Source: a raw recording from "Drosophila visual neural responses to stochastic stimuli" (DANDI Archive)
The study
The authors change ion channel expression in single cell types of the fly's motion-detection circuit and ask how the timing of excitatory and inhibitory inputs relates to the speed tuning of motion detection. Mi1 neurons are excitatory inputs to the direction-selective T4 cells.

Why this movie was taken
It is one of many recordings of Mi1 in control and manipulated flies; nobody chose it for what it shows. This living female expresses the bacterial sodium channel NaChBac in Mi1. The single grey panel is two-photon fluorescence (930 nm excitation) of the voltage indicator ArcLight in Mi1 in the optic lobe; it dims slightly on depolarisation. The session used visual stimuli, but those shown in this clip are not stored. The clip is an excerpt (raw frames 1065-1844 of 8498), with 4 raw frames averaged into each of 195 frames, about 0.31 s apart, 0 to 59.69 s, assuming 13 Hz (a series header says 3 Hz). Scale and orientation are not recorded. Frames appear already motion-corrected, so jumps or black margins may be artefacts; bleaching is not corrected. Contrast is fixed within the clip. Stripes or uniform flicker are probably stray stimulus light, and voltage signals may be too small to see.

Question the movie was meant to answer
How does the membrane voltage of Mi1 neurons expressing NaChBac respond over time to visual stimuli?

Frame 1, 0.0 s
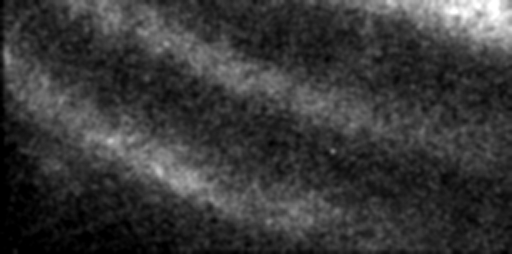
Mi1 neurons carry brightness-increase signals through the fly's motion circuit. There is one per visual column, and each runs through the medulla with arbors in layers M1, M5 and M9-10. From other work, L1 photoreceptor-target cells inhibit Mi1 through glutamate. Light hyperpolarises L1, so Mi1 is released and depolarises, passing cholinergic excitation to T4 dendrites in M10. T4 compares this input with differently timed inputs to extract direction. Mi1 normally signals with graded voltage. NaChBac adds a voltage-gated sodium current with slow inactivation, which could amplify or prolong depolarisations and so alter the timing T4 receives, although in some fly neurons it reduces excitability instead (PMC12487611). The experiment asks how it reshapes the response.

Here the arbors of many neighbouring Mi1 cells merge into two roughly parallel bands, with a third, much brighter region at one corner. The dark gaps are levels where Mi1 has only thin neurites. If the three are the M1, M5 and M9-10 arbors, the middle one must be M5, but orientation is unrecorded, so I cannot say which outer one is M1. Patchiness along a band may reflect columnar terminals, though noise is comparable in size. Differences in ArcLight brightness between layers mostly reflect how much labelled membrane is present, so this frame gives a baseline of structure, not of resting voltage.

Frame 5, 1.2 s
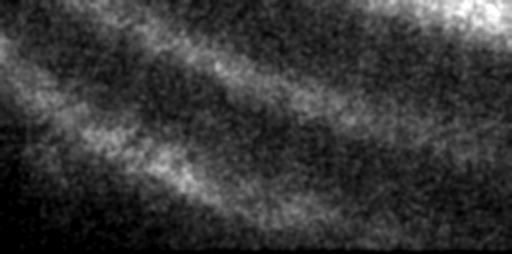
The Mi1 population shows no voltage response I can resolve over this first second. A shared depolarisation should dim ArcLight in all layers together, since each Mi1 cell spans them, but the three arbor layers vary by only a few percent from frame to frame and none falls and stays down. This does not mean the cells are silent. ArcLight changes by only a few percent in typical neurons, and each frame pools about 0.3 s, so a brief depolarisation would be diluted. Neighbouring columns also view different points in space and may respond out of step. A large, prolonged, synchronous NaChBac-driven plateau would be the easiest event to detect, and none is evident.

In the lower band, the arbors separate into clumps that recur in about the same places from 0.6 s on, so the patchiness there is probably real structure, perhaps terminals of individual columns or small groups. Their clearer outlines probably reflect slight tissue movement, as the shifting margins suggest, rather than remodelling or a local voltage change.

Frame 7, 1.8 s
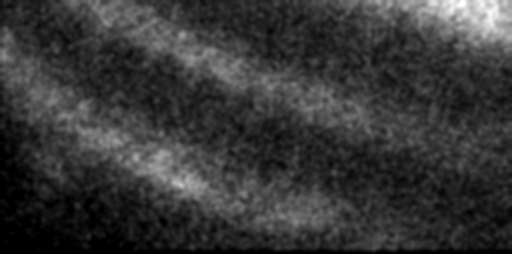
The Mi1 arbors dim together between 1.2 and 1.8 s: ArcLight falls by roughly 3 to 6% in all three layers over two consecutive frames. This is the direction and the layer-sharing expected if many Mi1 cells depolarised, because each cell runs across the layers and graded voltage probably spreads along most of its short neurites. However, the tissue slides sideways over the same frames and the fine pattern of the arbors becomes less crisp. Movement that carries the arbors slightly out of focus, or blurs them, would also dim every layer, so I favour it without excluding a small depolarisation.

The broad clumps persist, including the separate one further along the lower layer, which supports real differences in labelled membrane. The finer speckle rearranges each time, so it cannot be assigned to single terminals. NaChBac currents inactivate over roughly hundreds of milliseconds in other cells, so even an amplified depolarisation might affect only one or two of these frames.

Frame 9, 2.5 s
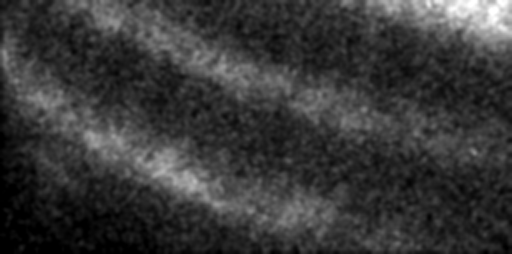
The Mi1 arbors recover the lost ArcLight brightness by 2.5 s. Relative to 1.8 s the neighbouring layer is about 4% brighter, the lower layer about 6% and the brightest layer about 5%, as they would be if many cells repolarised. But the tissue slides furthest at 2.2 s, when the lower layer is dimmest, and has returned by 2.5 s, when the arbors are crisp again. Brightness that follows the tissue's position this closely points to movement more than to Mi1 voltage, although a voltage change during the movement would be hidden.

Steady NaChBac effects would also be hidden here. If the channel held Mi1 slightly more depolarised at rest, ArcLight would be dimmer throughout, and without a control cell or a known voltage that cannot be separated from lower indicator expression. Only a change over time, shared across layers of the same columns and not tied to tissue movement, would be convincing evidence of a response.

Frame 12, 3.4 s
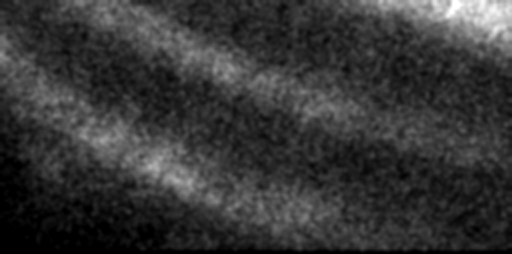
The Mi1 arbors dim again in a single frame at 3.4 s. Compared with 2.5 s, ArcLight falls by about 10% in the lower layer, 5% in the neighbouring layer and 3% in the brightest one. Depolarisation would dim all three, but at 3.4 s the tissue also makes its largest sideways excursion so far, exposing a black margin, and the clumps lose sharpness as well as brightness. Dimming, brightening and dimming again over about two seconds, in step with these excursions, fits arbors moving through the focal plane better than Mi1 cells cycling in voltage, although a small response could be hidden within it.

The fall is also much steeper in the lower layer than in the others. A slanted optical section may cut different columns in each layer, and more tissue movement may reach one than another, so unequal changes argue against a uniform response more strongly than against one in a few columns. ArcLight itself follows voltage over tens of milliseconds in other neurons (PMC3842285), so its speed would not hide a sustained NaChBac plateau.

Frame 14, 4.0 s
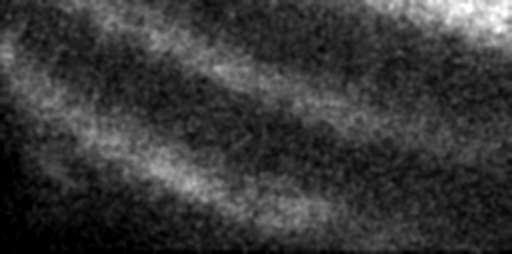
The Mi1 arbors brighten together after the dip at 3.4 s. By 4.0 s ArcLight is about 9% higher in the lower layer and 4% higher in the other two, and the clump further along the lower layer becomes especially distinct. Repolarisation spread through these cells would look like this, but the tissue has also slid back from its excursion. Movement through the focal plane remains the simpler account, although small responses in individual columns could still be hidden.

A faint patch of labelled membrane persists just outside the lower layer in all these frames, so it is probably real. It could be Mi1 neurites leading toward cell bodies, which lie beyond M1, or an out-of-focus part of the arbor layer. If it is the former, the lower layer would be M1, but the patch is too faint to settle the orientation.

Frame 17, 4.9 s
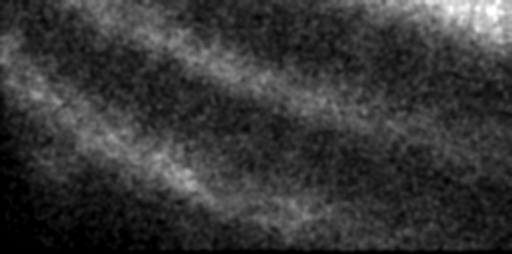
The Mi1 arbors dim once more by 4.9 s, with ArcLight down about 8% in the lower layer, 3% in the neighbouring layer and 6% in the brightest layer since 4.0 s. The lower layer also narrows: its main stretch tapers to a thin edge, and the separate clump further along becomes fainter. Depolarisation would dim ArcLight in place without changing where the membrane lies, and the tissue again slides sideways at 4.9 s, so a changed cut through the arbors explains most of this. A small shared depolarisation could be hidden beneath it.

In other fly neurons, such as clock neurons, NaChBac can drive large, slow depolarisations without sensory input. So far each shared dip lasts only one to three frames and comes with tissue movement, so it gives no clear sign that Mi1 cells are doing this in synchrony here. Cells firing out of step, or held steadily depolarised, would look the same as quiet ones.

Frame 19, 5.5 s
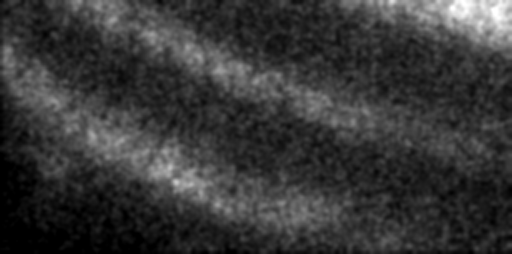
The Mi1 arbors brighten together again by 5.5 s, by about 3% in the neighbouring and brightest layers and 7% in the lower layer. Shared brightening is what ArcLight would report if many Mi1 cells hyperpolarised, as they do from other work when light dims. But the lower layer also regains width where it had tapered, and the tissue has shifted back. Voltage would not redraw the arbors' outline, so their return toward an earlier depth explains more, with a small hyperpolarisation possibly hidden beneath it.

The clump further along now joins the main stretch almost continuously. Mi1 arbors therefore probably tile this layer without a true break, with less labelled membrane, rather than none, in the stretch between the two.

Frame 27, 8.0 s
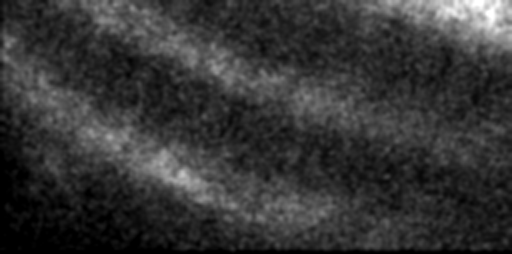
The Mi1 population still shows no voltage response I can resolve. The shared brightening at 5.5 s does not build. All three layers are dimmer at 8.0 s, by about 3 to 4% from their usual level, as a modest depolarisation would make them. But the neighbouring and brightest layers are back by the next frame, while the lower layer stays dull, and the tissue has shifted enough to expose a margin, so movement remains the simpler cause. The densest part of the lower layer keeps its place along the band throughout, which supports a fixed concentration of Mi1 membrane there rather than activity travelling between columns.

If the stimulus here was stochastic, as the dataset title suggests, each Mi1 would probably receive brief, irregular brightness changes and produce small, overlapping voltage fluctuations. Such responses are usually recovered by relating many minutes of signal to the known stimulus, so their absence by eye does not show that NaChBac leaves Mi1 timing unchanged.

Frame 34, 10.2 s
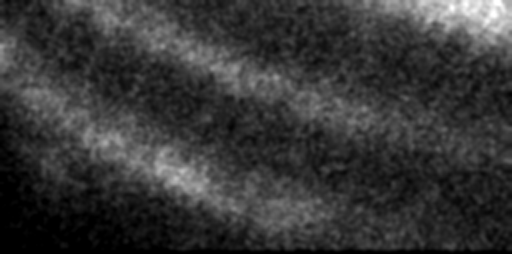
The Mi1 population still shows no voltage response I can resolve. The shared dullness at 8.0 s does not deepen into a sustained dimming, as a widespread, lasting depolarisation would. Both dimmer arbor layers regain it within about half a second and then fluctuate around the same brightness to 10.2 s, and the densest part of the lower layer stays in place while its outline wavers with small tissue shifts. Brief or asynchronous responses could still be averaged away.

The faint patch outside the lower layer contains a short streak, seen most easily at 8.6 and 9.8 s. When the first ten seconds are averaged it becomes a thin, slightly curved process in a fixed place, so it is probably a real labelled neurite rather than a flaw of a single frame. It runs along the outer face of the layer instead of leaving it at a steep angle. A fibre travelling along the surface before turning toward a cell body could do this, but so could a neurite of another labelled cell, so it still cannot tell us whether this layer is M1.

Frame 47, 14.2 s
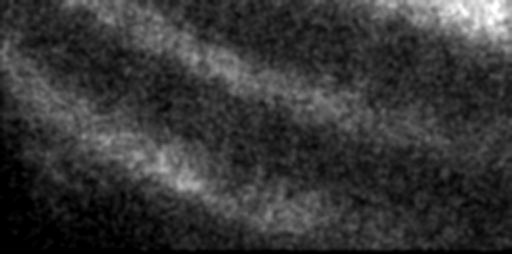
The Mi1 population still shows no voltage response I can resolve. The lower arbor layer looks more diffuse at 11.4 s, but its densest part is distinct again by 12.3 s, while the neighbouring layer narrows at 12.9 s and then fills out. A depolarisation shared along these cells should dim both layers together without changing their outlines, so small shifts through the focal plane remain the better explanation.

The densest part of the lower layer repeatedly resolves into two adjoining lobes, clearest at 10.8 s and again from 12.3 to 14.2 s. Their return in the same order along the layer suggests fixed concentrations of Mi1 membrane, perhaps arbors of neighbouring columns or small groups, although without a scale I cannot match a lobe to one cell. All three layers are about 1 to 2% dimmer than in the first four seconds. That is small enough for bleaching or movement, so there is no sign of a large, slowly building depolarisation.

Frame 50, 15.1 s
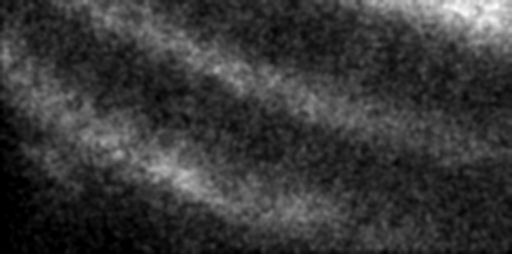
The Mi1 population still shows no voltage response I can resolve. From 14.2 to 15.1 s the lower arbor layer brightens by about 6%, broadens at its outer end, and fills in slightly between its densest part and the clump further along. The neighbouring layer brightens by less than 2%, and the brightest layer ends slightly dimmer. If many Mi1 cells were hyperpolarising, ArcLight should brighten along all three layers, so a small change in the depth of the section explains uneven filling of one layer better, although a change in a few columns could be hidden.

The two lobes are well separated at 14.5 s, run together at 14.8 s and are distinct again by 15.1 s, in the same order. That return fits fixed membrane concentrations, whereas the bright spot within the denser lobe at 14.8 s lasts a single frame and is probably noise. A NaChBac plateau lasting several hundred milliseconds should dim the same columns over consecutive frames, and I see no such run here.

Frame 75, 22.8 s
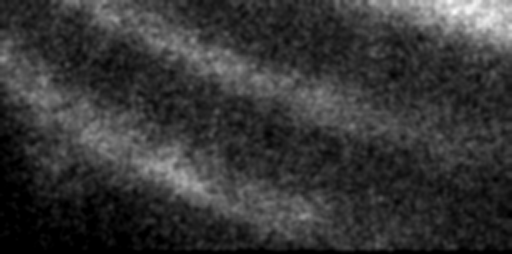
The Mi1 arbors show a brief shared dimming near the end of this interval. From 20.3 to 20.9 s ArcLight is about 2 to 3% low in the neighbouring layer and 3 to 4% low in the lower one for three consecutive frames, and both recover by 21.2 s. A depolarisation prolonged by NaChBac to nearly a second would look like this. But the brightest layer follows for only two of the three frames, and dips of this size elsewhere have come with tissue movement, so it is only a possible response. Otherwise, from 15.1 to 22.8 s, the two dimmer layers keep about the same brightness relative to each other.

The clump further along the lower layer looks thinner by 22.8 s, but the change is within its usual frame-to-frame scatter, so it need not reflect depolarisation of those columns. The densest part of the lower layer alternates between smoother and more lobed, yet stays in the same stretch, as fixed Mi1 membrane would.

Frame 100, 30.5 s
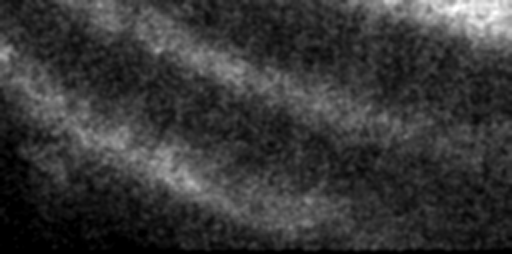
The Mi1 arbors dim together once in this interval: at 27.4 s ArcLight falls in the lower layer by about 7%, in the neighbouring layer by 4% and in the brightest layer by 2%. It is partly back at 27.7 s and slightly above its usual level by 28.3 s. A brief population depolarisation is possible, but the tissue also shifts sideways over these frames, so movement remains likelier. Both dimmer layers end the interval at 30.5 s about as bright as they began. The clump further along the lower layer, thin at 22.8 s, looks fuller by 24.0 s, a change within its usual scatter.

Toward the outer end of the lower layer, another patch of Mi1 membrane stands apart from the densest part at 25.2, 26.5 and 30.5 s, but blends into the band at 28.0 and 29.2 s. Its return in the same place suggests fixed structure, perhaps the arbors of another column or small group. With no clear net dimming over half a minute, a large, slowly building depolarisation looks unlikely.

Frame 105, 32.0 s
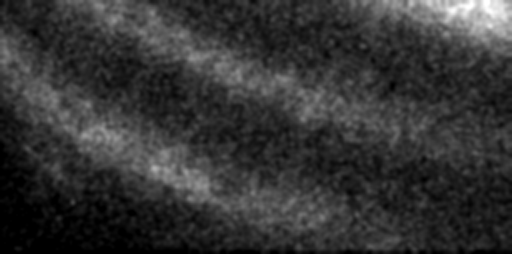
The Mi1 arbors begin to dim together. From 30.5 to 32.0 s ArcLight falls by about 5% in the neighbouring layer, 9% in the lower layer and 5% in the brightest one. In the neighbouring layer the fall is spread over the last three frames, from 31.4 s, rather than confined to one. This is the direction expected if many Mi1 cells depolarised, and a change running over consecutive frames in layers that the same cells connect is the pattern I would look for in a NaChBac-prolonged response. A slow drift of the arbors out of the focal plane would look similar, so the cause is open.

The patch of Mi1 membrane toward the outer end of the lower layer stands apart from the densest part at 31.1 s, joins it more continuously at 31.7 s, and is distinct again at 32.0 s. Its return in nearly the same place supports fixed differences in labelled membrane. The brief filling runs against the shared dimming, so noise and small tissue movement explain it better than a hyperpolarisation of those columns.

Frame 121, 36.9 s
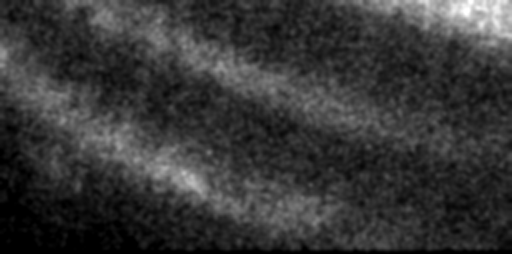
The Mi1 population shows the clearest event so far: all three arbor layers stay dim together for about five seconds. Until 36.6 s ArcLight averages about 4% below its preceding level in the neighbouring layer, 5% in the lower layer and 6 to 7% in the brightest layer, along nearly their whole length. It then returns within one frame, at 36.9 s. A population-wide depolarisation would dim ArcLight in this way, and NaChBac gives other neurons plateaus of more than 100 ms (PMC12487611). But its current inactivates, so a plateau lasting five seconds would probably need continuing drive.

The arbors' fine pattern also changes while they are dim. It matches the rest of the movie less well than at other times, and one flank of each dimmer layer loses more brightness than the other. Voltage would scale brightness without redrawing the pattern, so a temporary change in depth of section probably contributes and may explain it all. The two lobes in the lower layer keep their order, diffuse at 33.5 s and clearest at 34.5 s, as fixed Mi1 membrane would.

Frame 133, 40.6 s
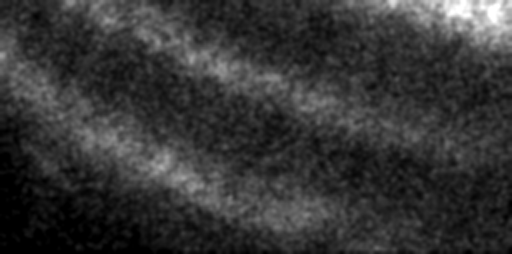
The Mi1 arbors hold the brightness they regained at 36.9 s for about two seconds, with all three layers close to their level before the long dimming. The tissue settles at the same moment: a black margin that had come and gone along one edge is absent from 37.2 s on. That coincidence, within a frame, makes a small movement of the brain the likeliest cause of the return. It does not rule out voltage, since a fly that moves or changes state could alter both.

From 39.4 to 40.6 s the neighbouring layer sits about 2% low and the lower layer fluctuates, falling 7% at 40.6 s, while the brightest layer is bright in that frame. A voltage shared along each Mi1 cell should move all three the same way, so this looks more like a changing section, although different columns could be cut in each layer. The two lobes keep their order, but the lobe nearer the layer's outer end is again the more distinct by 38.8 s, which supports fixed Mi1 membrane sampled through noise and movement.

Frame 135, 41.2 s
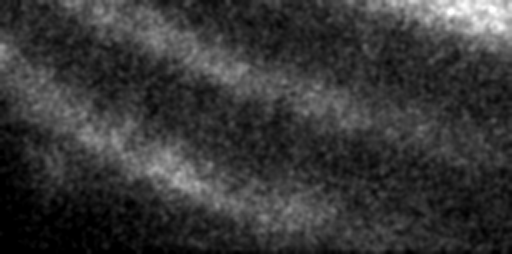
The Mi1 arbors in both dimmer layers are slightly low for two consecutive frames and then recover. ArcLight is about 2 to 3% down in the neighbouring layer and 4 to 7% down in the lower layer at 40.6 and 40.9 s, and both are within about 1% of their usual level by 41.2 s. A NaChBac-prolonged depolarisation of several hundred milliseconds could do this. But the brightest layer is above its usual level at 40.6 s and dims only at 40.9 s, and the neighbouring layer changes outline, narrow at 40.6 s and broader by 41.2 s. Since each Mi1 cell spans the layers, this mismatch favours arbors shifting through the optical section.

In the lower layer, the densest part stays distinct, and the clump further along varies by no more than its usual flicker. Small or asynchronous responses remain possible.

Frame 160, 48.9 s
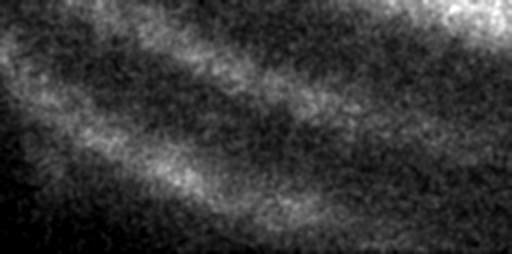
The Mi1 population shows no sustained voltage response from 41.2 to 48.9 s. All three layers dip at 42.8 s, by about 3% in the neighbouring layer, 8% in the lower layer and 6% in the brightest one, but all are back by the next frame. A brief synchronous depolarisation is possible, though single-frame dips of this kind have often accompanied tissue movement. Otherwise both dimmer layers fluctuate around the same brightness and end close to their level at 41.2 s. The clump further along the lower layer is compact at 42.5 s, broader and smoother at 44.9 and 46.5 s, and compact again by 48.9 s, changes that favour movement through the section.

The neighbouring layer is unevenly filled: two denser stretches with a weaker join between them recur at 42.5, 44.9 and 48.9 s. The join holds about a fifth less signal than its sides, in the same place when frames are averaged, so it is probably fixed Mi1 membrane structure, as in the lower layer.

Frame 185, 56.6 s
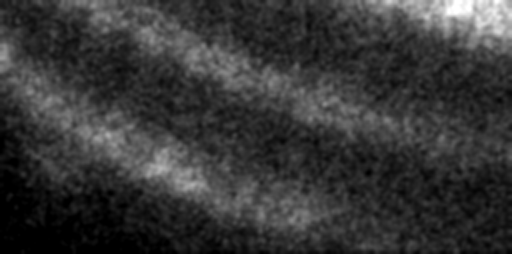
The Mi1 population shows no sustained voltage response here, and both dimmer arbor layers are about as bright at 56.6 s as at 48.9 s. The lower layer drops by about 5% in one frame at 52.3 s, but the neighbouring and brightest layers do not follow. Both dimmer layers are then brighter at 52.9 s, by 4 to 5%, with a smaller rise in the brightest layer. Hyperpolarisation could brighten them together, but the change lasts only a few frames and movement could do the same.

In the densest part of the lower layer, the two lobes merge at 52.9 s and separate again from 54.2 s in the same order, while the balance between them varies, as expected of fixed Mi1 membrane sampled through noise and movement.

Beside the patch nearer the layer's outer end, labelled membrane bulges faintly toward the neighbouring layer at 51.4, 52.9 and 55.4 s. When the frames of this interval are averaged, a thin labelled line continues from the bulge across the gap to that layer. It is probably Mi1 neurites crossing between layers, as each Mi1 must have.

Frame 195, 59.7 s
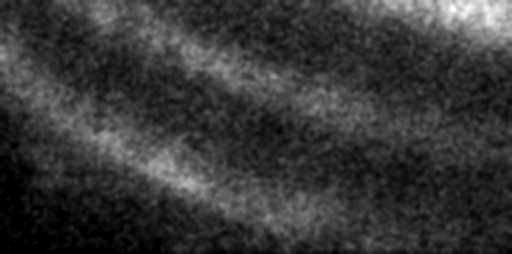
The Mi1 population ends the clip without a clear voltage response. Both dimmer arbor layers are close to their usual level at 59.7 s. The two lobes of the lower layer's densest part blur together at 58.2 s and are distinct again by 58.8 s, in the same order and without a matching dip in the neighbouring layer, so movement and noise remain likelier than depolarisation.

The weaker join in the neighbouring layer is clear again at 59.7 s, which supports uneven Mi1 membrane there. The bulge from the lower layer returns at 59.1 s, at the base of the thin labelled line that crosses to the neighbouring layer in averaged frames, so it probably marks crossing Mi1 neurites.

Over the minute, one event resembles a large, synchronous plateau: the dimming of all layers by about 4 to 7% from roughly 32 to 36.6 s. Its changed fine pattern and its end as the tissue settled make movement the likelier cause, but a depolarisation cannot be excluded. Small, brief or column-specific responses would need averaging against the known stimulus, and judging NaChBac's effect would need control Mi1 cells.

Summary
Mi1 neurons relay brightness increases through the medulla to T4 cells. From other work, light relieves their glutamatergic inhibition from L1, so Mi1 depolarises and excites T4. NaChBac adds a slowly inactivating, voltage-gated sodium current that could enlarge or prolong those depolarisations and alter the timing T4 receives, although in fly Kenyon cells it reduces excitability (PMC12487611).

ArcLight marks many merged Mi1 arbors in two dimmer layers and part of a much brighter third. If these are M1, M5 and M9-10, the middle one is M5, but which outer one is M1 is unknown. The layers often changed together by a few percent for one to three frames, as at 1.8, 3.4, 8.0, 20.3-20.9, 27.4 and 42.8 s, several times as the tissue slid sideways. The main event was longer: from about 32 to 36.6 s all three layers dimmed by 4 to 7%, then recovered within one frame at 36.9 s. Their fine pattern changed during it, and the tissue settled as it ended, so movement is the likelier cause. The densest part of the lower layer repeatedly separated into two lobes, which suggests fixed concentrations of Mi1 membrane. Both dimmer layers ended within about 3% of where they began.

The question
This movie does not answer the question. Without the stimulus record no change can be tied to light, and without a voltage-insensitive marker depolarisation cannot be separated from movement. The dimming at 32-36.6 s has the sign, the sharing across layers and the duration that a driven, NaChBac-prolonged depolarisation might have, but voltage would not redraw the arbors' pattern. A control Mi1 recording without NaChBac shows a larger shared dip of about 20%, also with a changed pattern, so such events do not require the channel. Small, brief or column-specific responses could be lost to averaging and movement, and bleaching could mask slow changes. Stimulus-aligned averages from NaChBac and control Mi1 would be needed.

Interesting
1. All three layers dim together for about five seconds and recover abruptly (32-36.9 s). It could be a change in depth of section, a depolarisation of the whole population, or both, if the fly moved or changed state. I am confident that the dimming is real and fairly confident that movement contributes. A second, voltage-insensitive colour and the stimulus times would separate these.

2. The lower layer's densest part returns as two lobes in the same order (14.2, 36.9, 58.8 s), and the neighbouring layer has a fixed weaker join. They could be arbors of neighbouring columns or small groups, or uneven indicator expression. I am confident that they are fixed, but not that they are columns. Sparse labelling and receptive-field mapping would test this.

3. Averaging reveals thin labelled lines crossing the gaps between layers, probably Mi1 neurites, and a thin process along the outer face of the lower layer. The latter could be a fibre leading to cell bodies, which would make this layer M1, or a neurite of another labelled cell. I am confident that it is real, but not what it is. Tracing it through a z-stack would decide.

